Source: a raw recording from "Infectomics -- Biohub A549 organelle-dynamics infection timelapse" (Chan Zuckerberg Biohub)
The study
The archive films live A549 human lung adenocarcinoma cells carrying fluorescent reporters, uninfected or infected with Zika or dengue virus, in 3D over time on a combined label-free and light-sheet microscope. This experiment has uninfected and dengue (MOI 5) fields.

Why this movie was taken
It is one of 30 fields labelled dengue, here well C3; nobody chose it for what it shows, and it may be uneventful. Left panel: fluorescence, green = SEC61B (endoplasmic reticulum), magenta = pAL40 (viral infection reporter). From general knowledge, not the record, such sensors are anchored in the endoplasmic reticulum and move into the nucleus once the viral protease cuts them. Right panel: label-free phase of the same field, one plane. 67 frames, 30 min apart, 3 to 36 h after infection (taking the archive's 'hours post perturbation' as the first frame); 0.227 µm per pixel. Fluorescence is a projection that may not span the whole cell depth, at gamma 0.7 and fixed contrast; bright parts can saturate. Bleaching, drift and focus are uncorrected. Row C wells look unlike row D whatever their label, so an unrecorded treatment is possible. Fields of one well can overlap.

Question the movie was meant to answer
Do the endoplasmic reticulum, the infection reporter's level and location, and cell shape and number change over this period, and if so when and in which cells?

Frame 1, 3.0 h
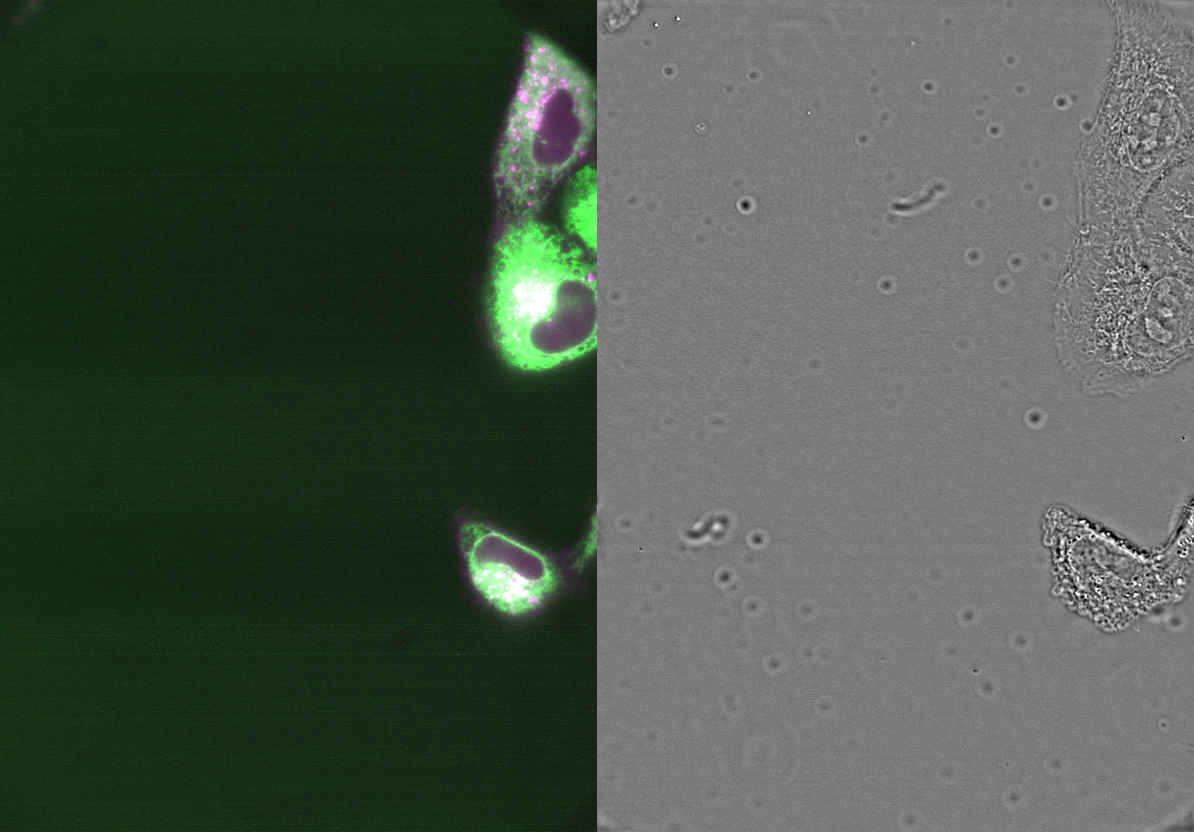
These A549 lung epithelial cells are at rest in the early hours after dengue exposure, and none shows clear reporter activation. SEC61B is a subunit of the channel that feeds new proteins into the endoplasmic reticulum (ER), so it marks the membrane that dengue is known to remodel into replication compartments. The pAL40 sensor is probably tethered to that ER until the viral protease NS2B-3 cuts it, freeing a fragment to enter the nucleus. The movie can therefore test whether, and in which cells, viral protein is made and the ER reorganises.

At 3 h only a small group of cells borders an empty, cell-free area. SEC61B fills the cytoplasm, rings the nuclei and is excluded from them. Its level differs widely between neighbours, probably reflecting unequal expression. The reporter is mostly cytoplasmic: it forms puncta in the dimmer upper cell and overlaps dense, partly saturated ER beside the indented nucleus of the cell below. The puncta might be aggregates or lysosomal material. Nuclei hold only a faint reporter haze, which could be baseline leakage or out-of-focus light, and serves as the reference for later change.

The upper cells are flat and spread, with visible nucleoli. The lower cell is smaller, granular and more contracted, perhaps stressed or poorly attached, but this early that cannot be assigned to infection.

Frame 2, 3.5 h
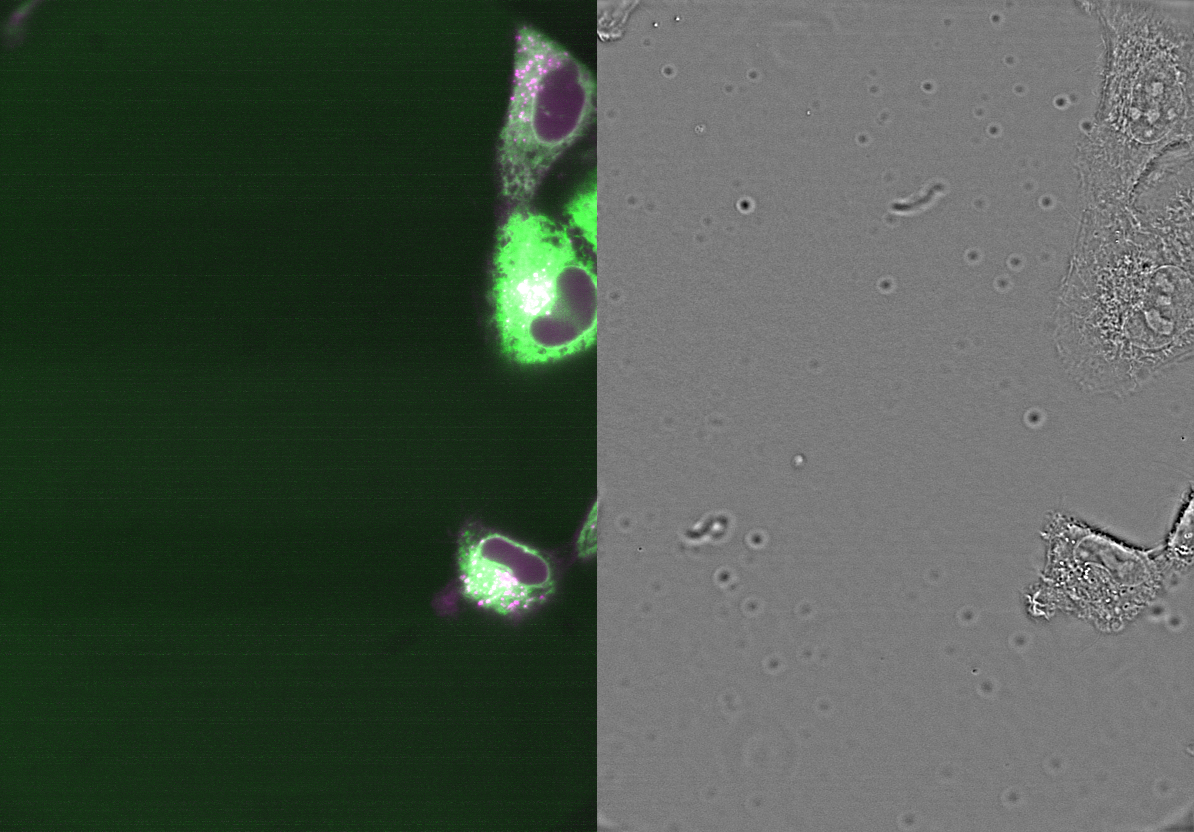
The cells are moving and reshaping, while the reporter still shows no sign of viral protease activity: nuclei keep the same faint haze, well below the perinuclear signal. The small lower cell has pushed out a new ruffle-like protrusion into the empty space, so it is motile rather than simply contracted. Actin assembly probably drives this, although a bleb is possible.

The protrusion carries pAL40 but almost no SEC61B. ER often lags behind a fast-growing edge, so some of the reporter is probably soluble or on other membranes, which weakens the assumption that it is all ER-tethered. Faint nuclear signal could then be baseline rather than cleavage.

In the upper cell, reporter puncta have gathered on one side of a now rounder nucleus, consistent with vesicle transport as the cell shifts. The bright cell's nucleus has a deeper-looking cleft with ER signal across it, perhaps pressed by the crowded perinuclear organelles. Neither change is specific to dengue.

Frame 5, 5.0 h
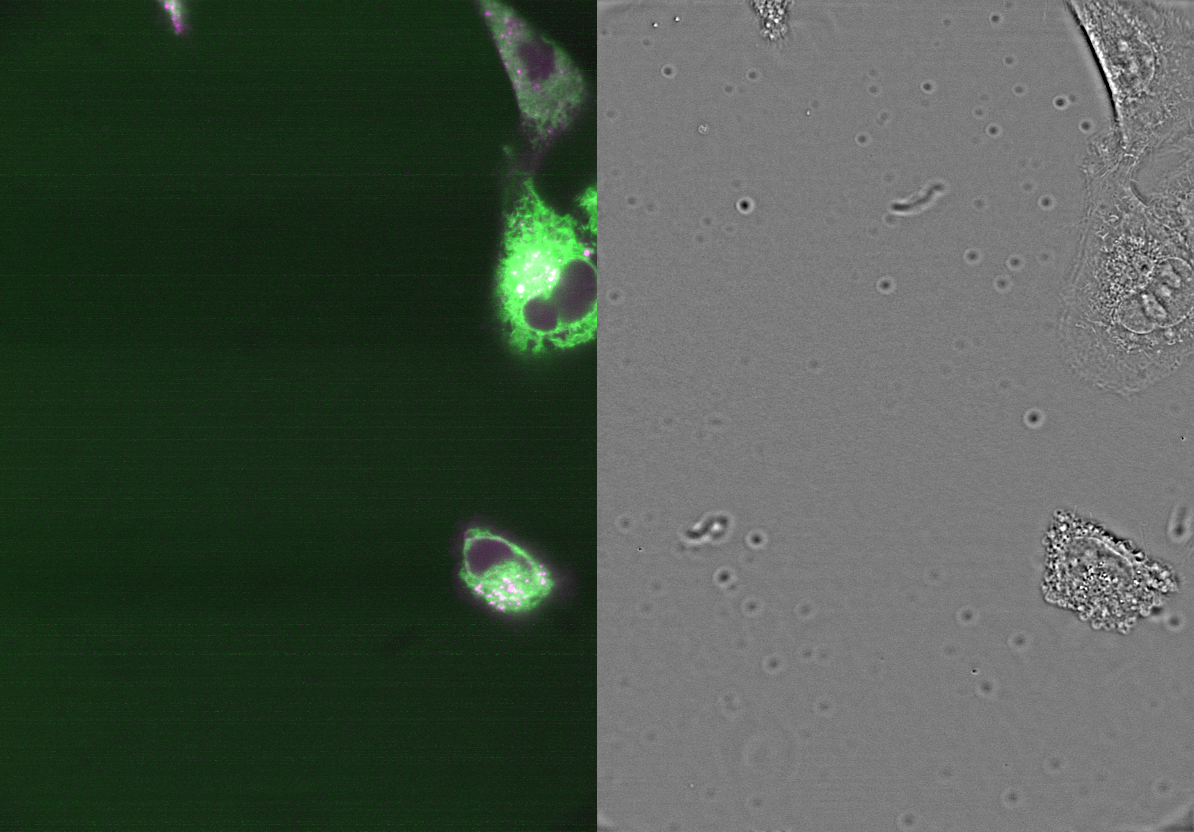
The cells are changing their contacts and tension, still with no sign that viral protease has released the reporter: nuclear pAL40 stays a faint haze. The small lower cell has lost its link to the neighbour beside it and withdrawn its protrusion by 4 h, and its margin is now knobbly. Rising actomyosin contractility with blebbing or small ruffles would explain this. Stress is possible, but the cell remains attached with an intact, ER-rimmed nucleus.

The upper cell has shifted away from the bright cell, leaving a narrow junction and a taut, straight free edge, as expected when a cell pulls against an adhesion. In the bright cell, less crowded peripheral ER now resolves as a network, perhaps through spreading, although focus or bleaching could contribute. Its nuclear cleft became shallower at 4.5 h and then deepened again, so it reflects reversible deformation or changing focus, not steady progression. Another cell's granular, reporter-rich process entered the empty area at 4.5 h, then partly withdrew.

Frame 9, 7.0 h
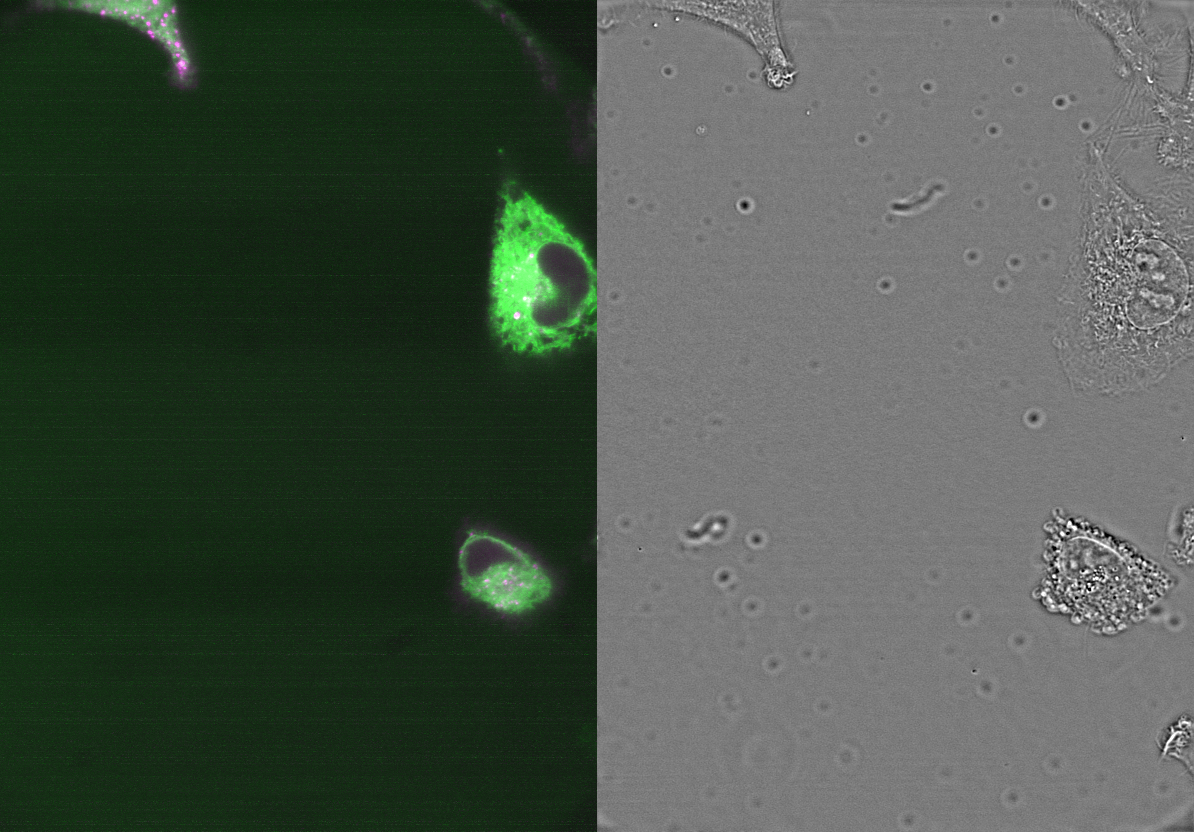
The cells are mainly migrating and remodelling adhesions, with no sustained nuclear pAL40 rise to indicate viral protease activity. The dim upper cell retreats from view; by 6.5 h fine strands span the gap between it and the bright cell, probably retraction fibres left at adhesions as the pulled junction gives way. Meanwhile, the process at the upper edge advances, ending in a granular, reporter-rich tip with little SEC61B, again suggesting that some pAL40 lies off the ER.

The bright cell keeps its ER network while its two nuclear lobes resolve into one bean shape by 5.5 h. Phase shows a nearly complete oval outline at 7 h, so the cleft may partly be ER lying over or pressing on the nucleus, rather than a deep fold alone.

The small cell's rounded surface bulges enlarge at 6.5 h, then shrink, favouring contractile blebbing in a still-attached cell. Its puncta look weaker by 7 h, but focus shifts could explain this.

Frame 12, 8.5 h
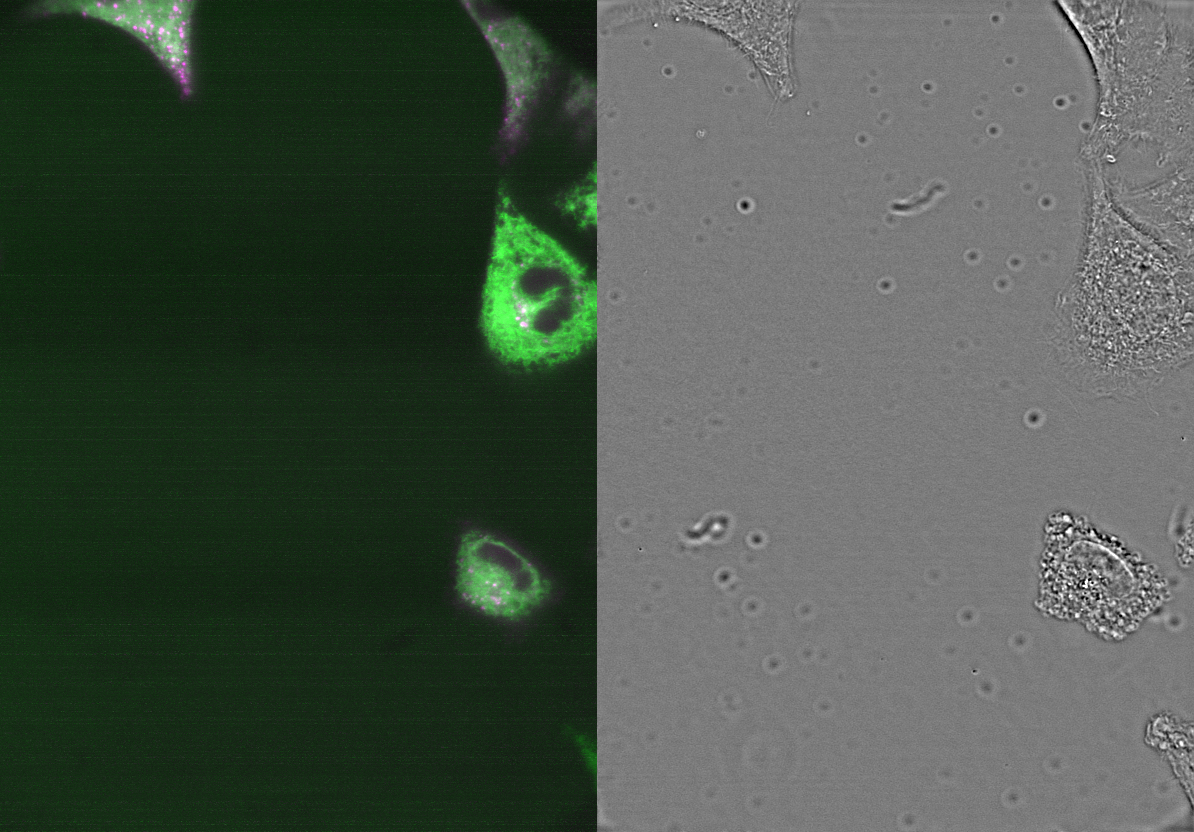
The cells are rebuilding contact rather than separating, and still without a nuclear pAL40 rise that would indicate viral protease activity. The dim upper cell has spread back over the gap once crossed by retraction fibres. Since 8 h it has met the bright cell at a narrow junction, and both now have smooth, taut edges, as if actomyosin tension is carried across it. My earlier reading of a junction giving way therefore described a temporary retreat.

In the bright cell, ER over the nucleus was a faint haze at 7.5 h, a wedge at 8 h and a bar nearly crossing it now. At the same time the nucleoli and nuclear outline, sharp in phase at 8 h, have become hard to see. Nucleoli disperse and the envelope is pulled inward as cells approach mitosis, so early prophase is possible, but ER lying over the nucleus and a focus change would look similar. Neither reading is specific to dengue.

The small cell still blebs. Its reporter puncta are clear again, so their earlier weakening was probably focus. The upper process has lost its ruffled tip and largely stalled, while processes of other cells briefly probe the empty area.

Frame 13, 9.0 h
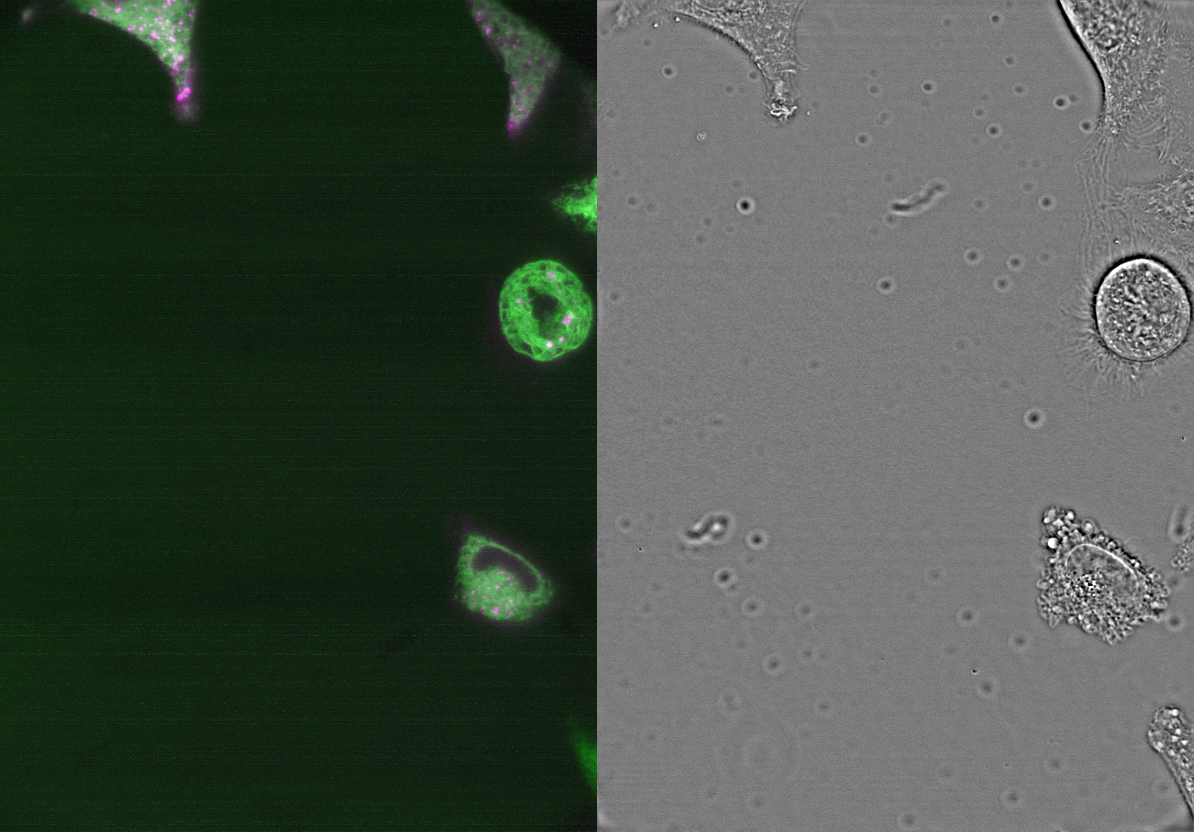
The bright cell has very probably entered mitosis. Within 30 min it turned from a spread teardrop into a smooth sphere, leaving radial retraction fibres where its edge had been. In other cells, such rounding comes from adhesion loss, cortical actomyosin tension and osmotic swelling.

Its SEC61B network is now curved, layered ER around an irregular dark centre with no clear nuclear rim, consistent with envelope breakdown and ER kept out of the spindle region. The reporter puncta that clustered beside the nucleus are scattered around that centre. Rounding before death is possible, but the smooth cortex and ordered ER argue against it; division would settle it. With the envelope probably open, nuclear pAL40 cannot report protease activity in this cell for now.

The rebuilt junction was brief: the upper cell has drawn back to a reporter-rich tip, with fibres spanning the gap. The upper process has regained its ruffled, reporter-rich end, while the small cell blebs more along one side around an intact nucleus without clear pAL40 gain.

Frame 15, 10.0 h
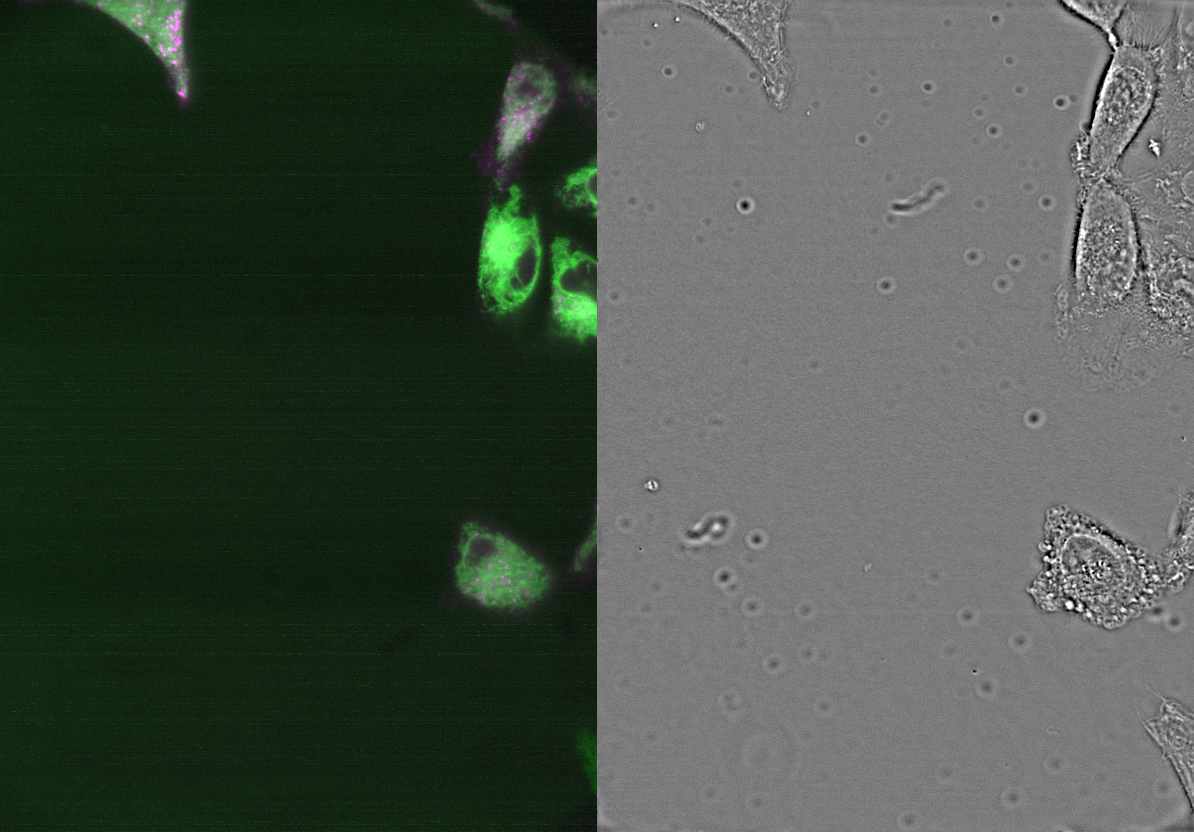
Two cells have now divided. The bright cell's mitosis is confirmed: by 9.5 h two bright cells lie side by side, each with ER around a nucleus-sized dark space, so segregation, furrowing and nuclear reassembly, although not seen directly, fit within 30 min. The dim upper cell has probably divided too. At 9.5 h two thick-edged cells lie end to end where one had been, and by 10 h only a narrow neck joins them. The one in view is small and compact, with a nucleus barely cleared of ER, as expected just after the envelope reforms.

The bright daughters spread quickly, probably along adhesions left by the retraction fibres: one sends an ER-filled process toward the dim cell and meets it at a narrow junction by 10 h. A gap in SEC61B separates the bright daughters, although abscission cannot be judged. Dense ER gathers beside each nucleus, as the secretory system probably recentres after division; none of this is specific to dengue.

Reporter puncta appear mainly in one bright daughter at 9.5 h, suggesting unequal inheritance, but depth could mislead. No nucleus shows a clear pAL40 rise. In the small blebbing cell, ER signal covers most of the nucleus while its oval phase outline persists, so overlying ER or focus is likelier than reporter entry.

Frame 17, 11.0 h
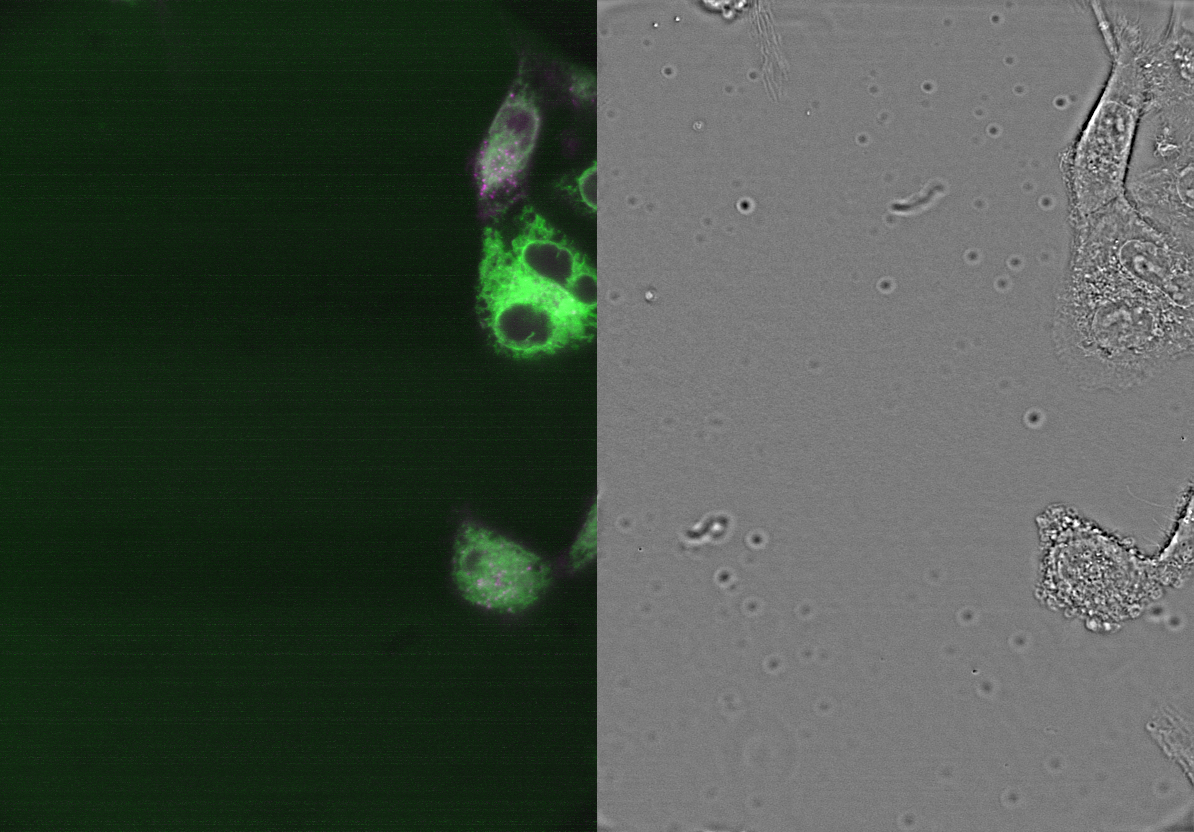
The two divisions are taking different courses. The dim cells are still joined by a straight, thin bridge carrying a dense ring-like swelling, most likely a midbody, so their cytokinesis is nearing completion. The daughter in view has a still-small nucleus, dense perinuclear ER and reporter puncta.

The bright daughters, by contrast, have flattened and lost the gap between them. At 10.5 h a dark strip still separated their SEC61B signal, but dense ER now runs without a visible border between two nuclei, and phase shows no boundary there either. Overlap of spreading daughters could hide a border, but cytokinesis regressing to a binucleate cell is equally plausible, since completed abscission was never shown. A third dark space at the field edge could be a nuclear lobe or a neighbour's nucleus.

Each bright nucleus is larger and contains prominent nucleolus-like structures, consistent with return to interphase. Short ER strands project into the nuclear areas, probably envelope folds or overlying ER. With the nuclear rims restored, low nuclear pAL40 is again informative and argues against strong protease activity.

The separate upper process pulled back rapidly after 10.5 h, leaving retraction fibres and a knobbly margin; mitotic rounding cannot be judged because most of that cell is out of view. The small cell is still blebbing.

